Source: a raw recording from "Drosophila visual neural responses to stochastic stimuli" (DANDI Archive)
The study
The authors alter ion channel expression in single neuron types of the fruit fly's motion-detection circuit, to ask how the timing of excitatory and inhibitory inputs relates to the speed tuning of direction-selective T4 and T5 cells. Mi1 is one of the excitatory inputs to T4.

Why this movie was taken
It is one of many recordings of neuron responses to visual stimuli, in control and manipulated flies; it was not chosen for what it shows. A living female Drosophila overexpresses the potassium channel slowpoke in Mi1. Axons of Mi1 in the optic lobe carry GCaMP6f (brighter when calcium rises), imaged by two-photon microscopy at 930 nm. One greyscale fluorescence panel. The clip covers 0 to 59.69 s in 195 frames, about 0.31 s apart, each averaging 4 raw frames (13 Hz assumed; the series header says 3 Hz, taken to be an error). It is an excerpt (raw frames 725-1504 of 11577). The stimulus during the clip is not stored; horizontal stripes or uniform background flicker are probably stray stimulus light. Frames appear already motion-corrected, so jumps and black margins may appear; 33 raw frames with large shifts were moved back. Lightly smoothed, fixed contrast, no bleaching correction. Scale not recorded; the picture may be rotated or mirrored.

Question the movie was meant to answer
Does calcium in Mi1 axons change over time during a visual-stimulus session in a fly overexpressing slowpoke, and if so where and how quickly?

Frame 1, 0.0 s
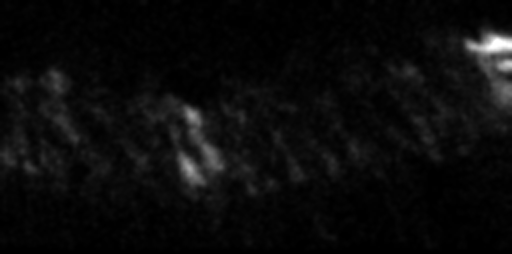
Mi1 neurons repeat once per column across the fly's medulla, each relaying brightness from one point in visual space. In other work, light increments reduce glutamate release from the lamina neuron L1, relieving inhibition of Mi1. Mi1 then depolarises in a graded way, calcium enters its terminals, and acetylcholine excites T4 dendrites in the medulla's deep layer M10. T4 compares this input with differently timed neighbours to compute direction. Here Mi1 carries extra slowpoke, a potassium channel opened jointly by depolarisation and calcium, which should speed repolarisation and perhaps shorten or shrink each response. The recording asks whether axonal calcium still changes, where, and how fast.

At the start, most Mi1 axons report little calcium: the slanted, roughly parallel processes forming a band across the medulla barely rise above background. Two neighbouring processes stand out, brightest toward one end, where the axon probably swells into a terminal. They may be responding to light in their small receptive fields, or may simply hold more GCaMP6f; a single frame cannot separate these. The very bright structure at the tissue edge could be strongly labelled neurites or autofluorescent tissue, so only its change over time would mark it as active.

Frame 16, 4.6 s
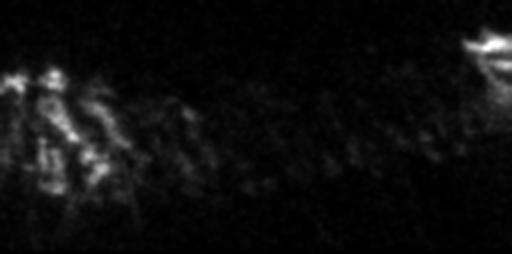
Calcium has fallen in one pair of Mi1 axons and risen in a separate group of columns, so extra slowpoke does not abolish calcium signalling here. The pair that stood out at the start dims after about 1.5 s and nearly matches its neighbours by 2.5 s, so its brightness was largely calcium rather than extra GCaMP6f. Around 1.5 to 3 s many axons across the band brighten weakly. Then the outermost axons, far from the bright edge structure, light up at 4.3 s, and several adjacent axons just inward join strongly by 4.6 s, from shaft to terminal swellings.

Their shafts were already faintly visible in the same places, which argues for calcium entry rather than a focus shift. A bright feature probably reached the outermost receptive fields first. The rest of the band falls below its earlier level, perhaps because light dimmed there or through surround inhibition, which Mi1 shows in other work. The edge structure stays bright throughout, so it gives no sign of a comparable response.

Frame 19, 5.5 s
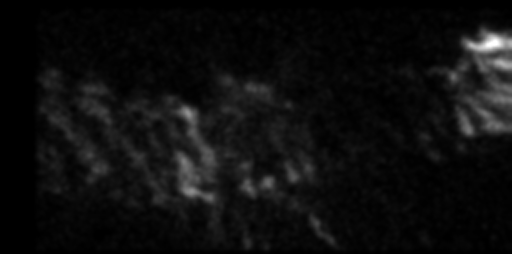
A band of calcium activity is travelling through the Mi1 array, column after column, toward the bright edge structure. The outermost axons begin to fade by 4.9 s as their inner neighbours peak. The next axons inward are strongest by 5.2 s, and by 5.5 s weaker signal has appeared further along. A bright edge or bar sweeping the eye probably drives each column in turn, giving T4 the staggered inputs it needs to compute direction.

Each response is brief. The first axons dim clearly within about 0.6 s, as calcium is cleared and GCaMP6f releases it; extra slowpoke may hasten this, but without a control its share is unknown.

Thin processes beyond the swellings appear as the axons they continue become active, so they probably carry calcium too. At 5.5 s the tissue has also shifted, so part of the final dimming and the extra neurites at the edge structure may reflect movement.

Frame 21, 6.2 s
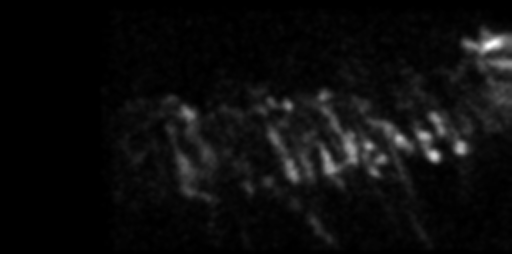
The wave of Mi1 activity has crossed the rest of the array, so calcium is now highest in the columns next to the bright edge structure, about 1.5 s after the outermost columns peaked. The axons that led at 5.5 s fade, while shafts and swellings in the middle of the band peak at 5.8 s. The columns nearest the edge structure are faint at 5.8 s and clearly stronger at 6.2 s, with calcium most prominent in their rounded swellings, where Mi1 may release acetylcholine onto T4. All these columns began rising within one averaged frame, so their exact order is only partly resolved; a moving bright edge or bar still fits best.

Thin processes beyond the swellings brighten in line with the axons that are active, which favours calcium spreading along whole cells. The tissue is still moving, since neurites below the edge structure disappear, so a focus change may add something to the rise. Extra slowpoke evidently leaves this columnar sequence intact.

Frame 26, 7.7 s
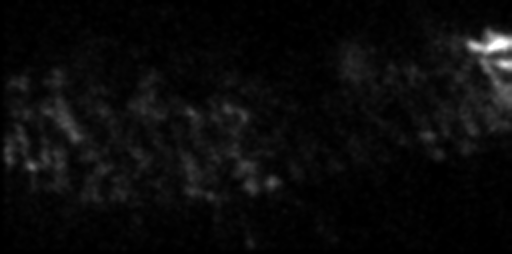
The wave of Mi1 activity has left the columns beside the bright edge structure, and their terminals return to low calcium within about 0.6 s. Axons in the middle of the band dim first, by 6.5 s; the terminals nearest the edge structure are still clear then but faint by 6.8 s, as expected if they were excited last. Calcium is probably pumped out or buffered once the bright feature passes, and GCaMP6f's own unbinding limits how fast this appears. The inner half then stays nearly dark.

One pair of axons nearer the far end stays raised until about 7.1 s, so decay is not uniform, perhaps because light lingered in their receptive fields.

From 7.1 s, far-end axons and a few mid-band terminals brighten weakly, possibly the start of another response. Fine processes beyond the band fade together with the axons they continue, while the neurites below the edge structure change little, so this fall is mostly calcium.

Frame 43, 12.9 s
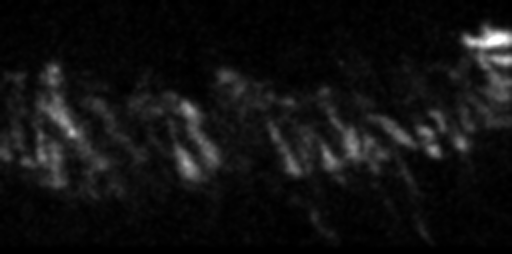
Calcium now rises in separate patches of the Mi1 array at very different speeds, unlike the earlier brief travelling wave. A few swellings just inward of the mid-band pair rise and fall first, strongest near 8.0 s. Far-end axons brighten by 8.6 s and stay raised to 12.9 s, supporting the earlier hint of a new response. The pair climbs slowly from about 9.5 s and is strong by 11 to 12.9 s, while neighbouring columns stay dim. Extra slowpoke therefore does not prevent calcium from staying high for seconds, perhaps because light persists in those receptive fields.

Then the inner columns, dark at 12.6 s, light up in shafts and swellings by 12.9 s, from beside the edge structure outward toward mid-band; the columns nearer mid-band are weaker at this moment. A fresh local brightness increase probably drives them. Thin processes beyond the band brighten with these same axons, as they did during the wave, which favours calcium entry over refocusing. The edge structure again barely changes.

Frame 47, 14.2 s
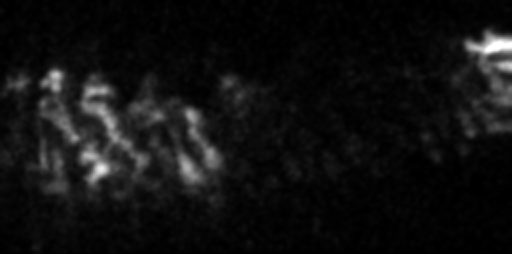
A second wave of calcium is crossing the Mi1 array, this time away from the edge structure, opposite to the first. The columns nearest the edge structure peak at 12.9 s and the next ones outward at 13.2 s; both then collapse and are nearly dark by 13.8 s. Part of the mid-band pair peaks at 13.5 s and a swelling just inward of it at 13.8 s, and by 14.2 s the axons between the pair and the far end are at their brightest, in shafts and swellings. A bright edge or bar sweeping the eye the other way probably drives each column in turn, and extra slowpoke leaves this reversed order intact.

Far-end axons, raised for seconds, dip by 13.8 s just before they brighten again. Surround inhibition from the approaching feature or a darkening ahead of it could do this, though movement may add to it. The pair was already active before the wave reached it, so sustained and passing signals add together in those cells.

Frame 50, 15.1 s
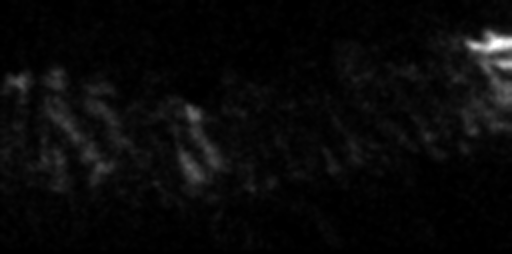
The second wave of calcium leaves the Mi1 array through its outermost columns, completing a crossing away from the edge structure in about 1.3 to 1.6 s, much the same pace as the first wave in the opposite direction. The axons between the mid-band pair and the far end fade from 14.2 s, while the outermost swellings and far-end shafts peak at 14.5 s. By 15.1 s all are faint along shafts and swellings. This order fits a bright feature leaving the receptive fields at the far end last.

These columns rise and fall within about 0.7 to 0.9 s even though some had held calcium for seconds beforehand, so the same axons can produce both kinds of signal despite extra slowpoke.

The mid-band pair dims less and is now among the most active axons in the band; persistent local light or higher resting GCaMP6f signal could explain it. Inner shafts and terminals reappear only faintly, too weakly to separate renewed calcium entry from refocusing.

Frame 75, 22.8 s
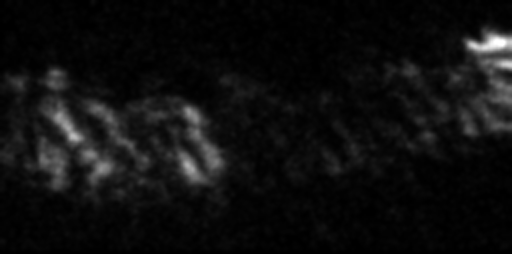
Calcium first falls to a low point across nearly the whole Mi1 array, then climbs back over several seconds in the outer half only. By 16.3 s even the mid-band pair has faded almost to its neighbours' level, which weakens the idea that higher resting GCaMP6f kept it bright. However, neurites below the edge structure sharpen at the same time, so a focus shift probably deepens this trough.

A far-end axon is already recovering at 17.5 s and clearer by 19.1 s, when the pair reappears. The pair strengthens through 21.5 s, while the axons between them gain most by 22.8 s, in shafts and terminal swellings. Inner mid-band shafts, faintly visible until 20.3 s, dim as the pair rises, so the recovery is not a uniform change in focus.

This gradual, regional rise resembles the earlier sustained responses rather than the fast wave. Slowly increasing or persistent light in those receptive fields probably drives it, and extra slowpoke again does not prevent calcium from building up over seconds.

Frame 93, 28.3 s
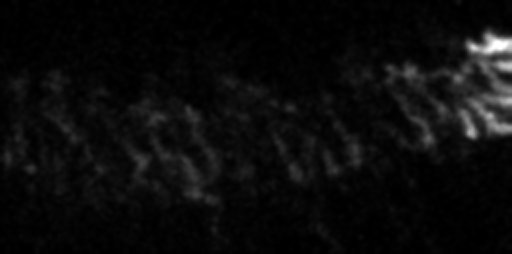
A third wave of calcium crosses the Mi1 array, again away from the edge structure and about 12 s after the second. Most of the band first sinks to a low level by 24.3 s. The columns beside the edge structure then light up at 24.6 s, the inner shafts at 24.9 to 25.2 s, axons around mid-band at 25.8 s and the far-end group at 26.2 to 26.5 s; the outermost swelling is last, at 26.8 s. Nearly all are faint by 27.4 s. A bright edge or bar sweeping in the same direction as the second fits, and extra slowpoke leaves the order and pace unchanged.

The mid-band pair stays high from 22.8 to 25.8 s and falls only after the wave has passed it, so a lasting signal ends there rather than a brief one. Some far-end axons rise early, at about 25 s, before the wave arrives, so local input overlaps with it; movement blurs 25.5 s. By 28.3 s inner columns and the edge neurites sharpen together, which suggests refocusing more than calcium entry.

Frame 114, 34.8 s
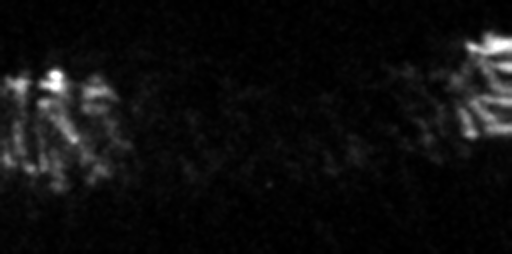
Far-end Mi1 axons hold moderately raised calcium for several seconds, then respond strongly within about a second while the rest of the array goes quiet. Their shafts brighten by 29.5 s and stay visible through 33.8 s, probably under persistent light. Columns beside the edge structure also strengthen at 29.5 s but fade by 31.4 s, so the two regions again follow separate courses.

The outermost axons light up first, at 34.5 s, and by 34.8 s several adjacent far-end cells follow. Their swellings at one end are brightest, but those at the opposite end have also risen two- to threefold in that step. Mi1 arborises in several medulla layers, so calcium entry may differ between them; the axons' slant or a tilt in focus could also exaggerate the contrast.

Mid-band axons simultaneously fall below their earlier level, repeating the pattern at 4.6 s. Local brightening with surround inhibition, or darkening elsewhere, fits; the steady edge structure argues against a general signal loss.

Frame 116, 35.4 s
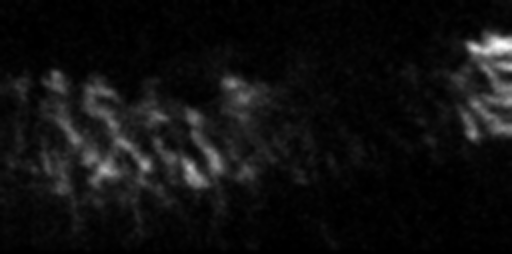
A fourth wave of calcium is crossing the Mi1 array, back toward the bright edge structure like the first, about 30 s earlier, and at a similar pace, but opposite to the second and third. The outermost axons fade from 34.8 s, the next column inward is strongest in shaft and swellings at 35.1 s, and by 35.4 s several cells farther in, silent 0.6 s earlier, have lit up. A bright edge or bar sweeping the eye in alternating directions probably explains this, and extra slowpoke again leaves the columnar order intact.

Within the outermost axons, the swelling at one end is already dimming at 35.1 s as the opposite swelling brightens. In the first wave both ends peaked in the same frame, so a fixed delay between medulla layers is doubtful; overlapping slanted axons could mimic it.

Thin processes reappear beyond the swellings of the axons that are now active, as at 5.5 s, so they probably carry calcium along the same cells.

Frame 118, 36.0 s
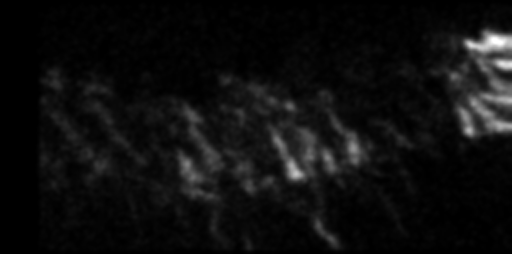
The fourth wave of Mi1 calcium has moved past mid-band into the inner columns, leaving the axons behind it to recover. The far-end cells dim sharply within one averaged frame, by 35.7 s, and are only faint by 36.0 s. The mid-band pair stays strong through 35.7 s and then weakens. Inner axons, nearly dark at 35.4 s, rise at 35.7 s and are brightest at 36.0 s, while columns beside the edge structure are still faint. A bright feature sweeping the eye again fits, and these quick, ordered responses persist despite extra slowpoke.

Swellings at one end, just inward of the pair, light up about 0.3 s before those at the opposite end. In the waves that ran the other way they lagged by about 0.5 s instead. The order therefore follows the direction of the wave, as expected if the two swellings belong to cells looking at different points, and not a delay along each axon.

The tissue shifts markedly by 36.0 s, but thin processes brighten only in line with the active inner axons, so their calcium probably rises too.

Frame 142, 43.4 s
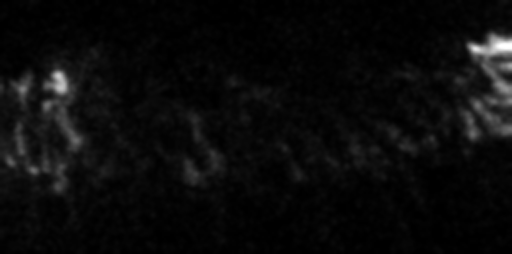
The fourth wave of Mi1 calcium ends beside the edge structure, and outer axons then build up calcium again. The inner columns peak at 36.3 s and those nearest the edge structure at 36.6 s, and most are nearly dark by 37.2 s, as expected if a bright feature reached the edge side last.

The mid-band pair is strongest at about 38 s, when the axons from there to the far end also brighten briefly and weakly together, then it stays raised past 39.7 s before weakening. Far-end shafts and swellings climb from 39 to 42.2 s, again a response lasting seconds despite extra slowpoke, probably under persistent or slowly rising local light.

From 42.5 s most of the band falls, and by 43.4 s the swelling at one end of a far-end axon brightens sharply, the outermost shafts with it, more weakly. This repeats the pattern at 4.6 and 34.8 s, in which columns ahead go quiet as the outermost ones light up. The edge neurites also change, so a tilt in focus could exaggerate the contrast.

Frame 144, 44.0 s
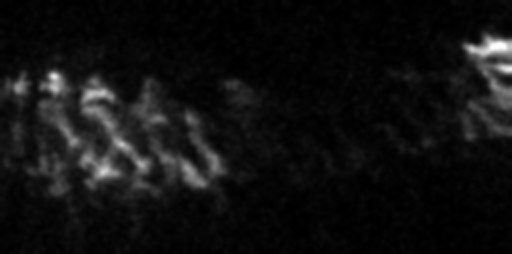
A fifth wave of calcium is crossing the Mi1 array, again toward the bright edge structure and only about 9 s after the fourth. The far-end cell that brightened at 43.4 s gains calcium along its shaft by 43.7 s, while the next column inward, nearly silent before, lights up in shaft and swellings. By 44.0 s the outermost shafts are fading, that next column is stronger, and the mid-band pair and the axon beside it have joined. A bright edge or bar sweeping the same way again fits. The inner half stays dark, so the wave has not reached it.

In the column recruited at 43.7 s the shaft and both swellings rise together, with the end opposite to the early swelling, if anything, slightly ahead. This again speaks against a fixed delay between medulla layers. A swelling just inward of the pair is beginning to brighten, as its place in the sequence predicts. Extra slowpoke still permits rapid, ordered responses soon after sustained activity.

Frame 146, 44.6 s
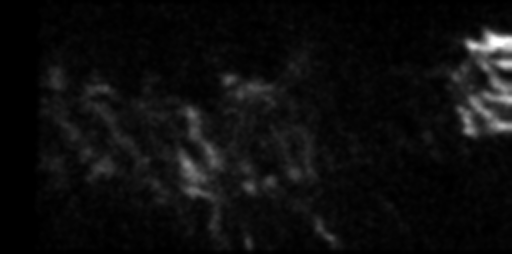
The fifth wave of Mi1 calcium has reached the mid-band and is recruiting the first inner columns as the far-end axons recover. The far-end shafts and swellings lose much of their signal together by 44.3 s and are faint by 44.6 s. The mid-band pair peaks at 44.3 s and weakens only modestly, as expected if the bright feature reached it later. Rapid decay after this response again contrasts with the same axons' seconds-long signals.

Just inward of the pair, swellings at one end brighten by 44.3 s, and thin shafts and small swellings at the opposite end appear at 44.6 s. They led in the same way in the first and fourth waves and lagged in the second and third, so their order follows the sweep across receptive fields and not a delay between medulla layers.

The tissue shifts at 44.6 s and the edge neurites sharpen. Similar shifts came midway through the earlier waves toward the edge structure, so the fly may be moving in response to the stimulus, or the travelling signal may mislead the frame alignment.

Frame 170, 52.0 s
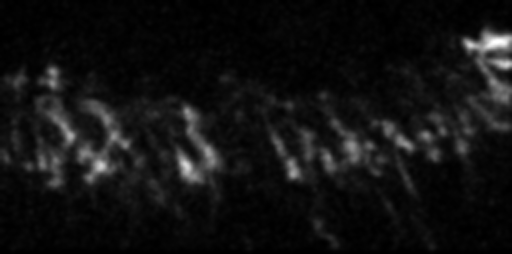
The fifth wave of calcium finishes and leaves Mi1 quiet. It peaks in the inner axons at 44.9 s and beside the edge structure at 45.2 s; by 45.8 s only the mid-band pair stays clearly raised, and by 47.1 s nearly the whole array is low.

Calcium then builds in a different mode. Far-end axons rise by 48.3 s, the next column inward lights up in shaft and swellings by 49.5 s and is stronger at 50.8 s, and the pair is bright by 52.0 s. Unlike in the waves, the earlier columns stay active as later ones join. Light probably spreads over these receptive fields and persists, and extra slowpoke again fails to cut the response short.

The inner columns, dark at 51.7 s, light up within one averaged frame at 52.0 s, while axons just inward of the pair stay dark. This is how the second and third waves began, at 12.9 and 24.6 s. Thin processes brighten with these same axons, which favours calcium entry, although the edge neurites also change.

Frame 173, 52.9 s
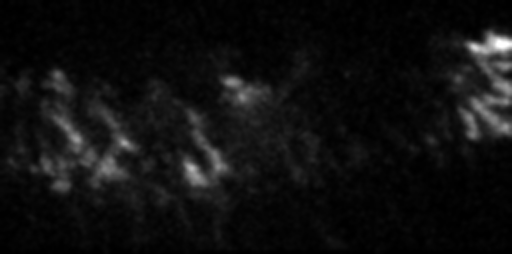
A sixth wave of calcium is crossing the Mi1 array, away from the edge structure like the second and third. The columns nearest the edge structure peak at 52.0 s and the next ones outward at 52.3 s; inner shafts then dim and are nearly dark by 52.9 s. By then the signal has reached a swelling just inward of the mid-band pair, which brightens abruptly, as it did at the same stage of the two earlier waves in this direction. A bright edge or bar sweeping that way again fits.

Far-end axons that had held calcium for seconds dim by 52.9 s, before the wave arrives, which suits surround inhibition or darkening ahead of the bright feature.

The first and fifth waves, and the second and sixth, each match in direction and lie about 39 s apart, so a repeated stimulus sequence is likely, with responses reproducible despite extra slowpoke. Finger-like neurites sharpen below the edge structure midway through this wave as in earlier ones, so movement may recur with the stimulus.

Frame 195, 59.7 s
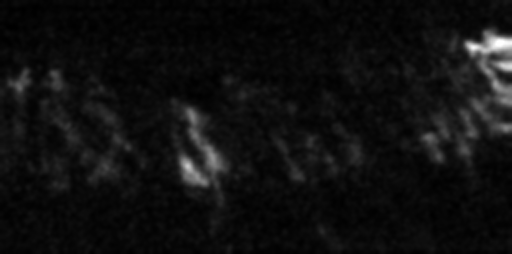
The sixth wave completes its crossing, then almost every column responds at once and the mid-band pair stays active. The wave reaches the axons between the pair and the far end at 53.2 s and the outermost swellings at 53.5 s, about 1.4 s after the edge side, and the whole array is low by 54.5 s.

At 54.8 s outer, mid-band and inner axons rise together, peaking at about 55.1 s. Background light jumps at the same moment and horizontal stripes appear, probably stray stimulus light, so the whole visual field has probably brightened. This fits Mi1 as an ON cell. The background then stays high while most columns fall by 56.3 s, so their calcium adapts or is suppressed under steady light and does not simply follow brightness.

The pair stays strong to the end and columns beside the edge structure remain modestly raised; they may see lasting bright patches or differ in gain. Mi1 thus shows both subsecond and seconds-long signals despite extra slowpoke; its effect on timing needs controls.

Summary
Mi1 cells repeat once per medulla column and relay local brightness to T4, which computes direction from differently timed neighbours. GCaMP6f reported calcium in Mi1 axons, shafts and swellings.

Activity took three forms. Six times calcium swept the whole array column by column, in both directions: toward the bright edge structure at about 4.6 to 6.2, 34.5 to 36.6 and 43.7 to 45.2 s, and away from it at about 12.9 to 14.5, 24.6 to 26.8 and 52.0 to 53.5 s. A bright edge or bar sweeping the eye back and forth probably drove these waves. Between them, patches followed their own courses: far-end axons and a mid-band pair stayed raised for seconds (8.6 to 14, 19 to 26 and 48 to 53 s). Finally, at 54.8 s nearly all columns rose together as background light jumped, then most faded within about 1.5 s while the pair stayed high to the end. Movement altered some frames during the waves, but the column order recurred each time.

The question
The movie answers this partly. Mi1 calcium clearly changes over time despite slowpoke overexpression, along the whole band: outer axons are active and inner ones dark at 44.0 s, inner columns are raised at 12.9 s, and the pair dominates at 59.7 s. A wave crosses the array in about 1.3 to 1.8 s in either direction. Where a column was quiet beforehand, its response lasts about 0.5 to 1 s at half height, near the limit of averaging and GCaMP6f kinetics; other signals last seconds. In other recordings of the dataset, apparently under a different stimulus, one slowpoke fly and one sodium-channel fly held calcium raised across the array for about 5 s at a time, so duration probably depends strongly on the stimulus. Without the stimulus record or control flies shown the same stimulus, the movie cannot show whether slowpoke alters amplitude or timing.

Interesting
1. Individual columns responded with similar strength to sweeps in both directions, as expected if direction selectivity first arises in T4. Swellings just inward of the pair led those at the opposite end by about 0.3 to 0.5 s in one direction and lagged by 0.5 to 0.6 s in the other, which fits different viewing points and not a delay between medulla layers. Confidence is high for the reversal, moderate for equal strength. Known bars at several speeds, with single labelled cells, would test it.

2. Many columns dimmed just before a wave reached them, in both directions (mid-band at 4.6, 34.8 and 43.4 s; far end at 13.8 and 52.9 s), and most of the array fell to its lowest levels soon after a wave. This could be surround inhibition or a dark region beside the bright feature. Confidence is moderate for the pattern and low for the cause. Small spots and annuli, with and without blocked inhibition, would separate them.

3. The mid-band pair repeatedly held calcium for seconds while its neighbours were dim, yet nearly matched them at 2.5 and 16.3 s, and it stayed high after 54.8 s when most columns adapted. It may see persistent light, or differ in GCaMP6f or slowpoke level. Confidence is moderate that calcium varied, low about why. Receptive-field mapping, uniform flashes and a calcium-insensitive co-label would help.

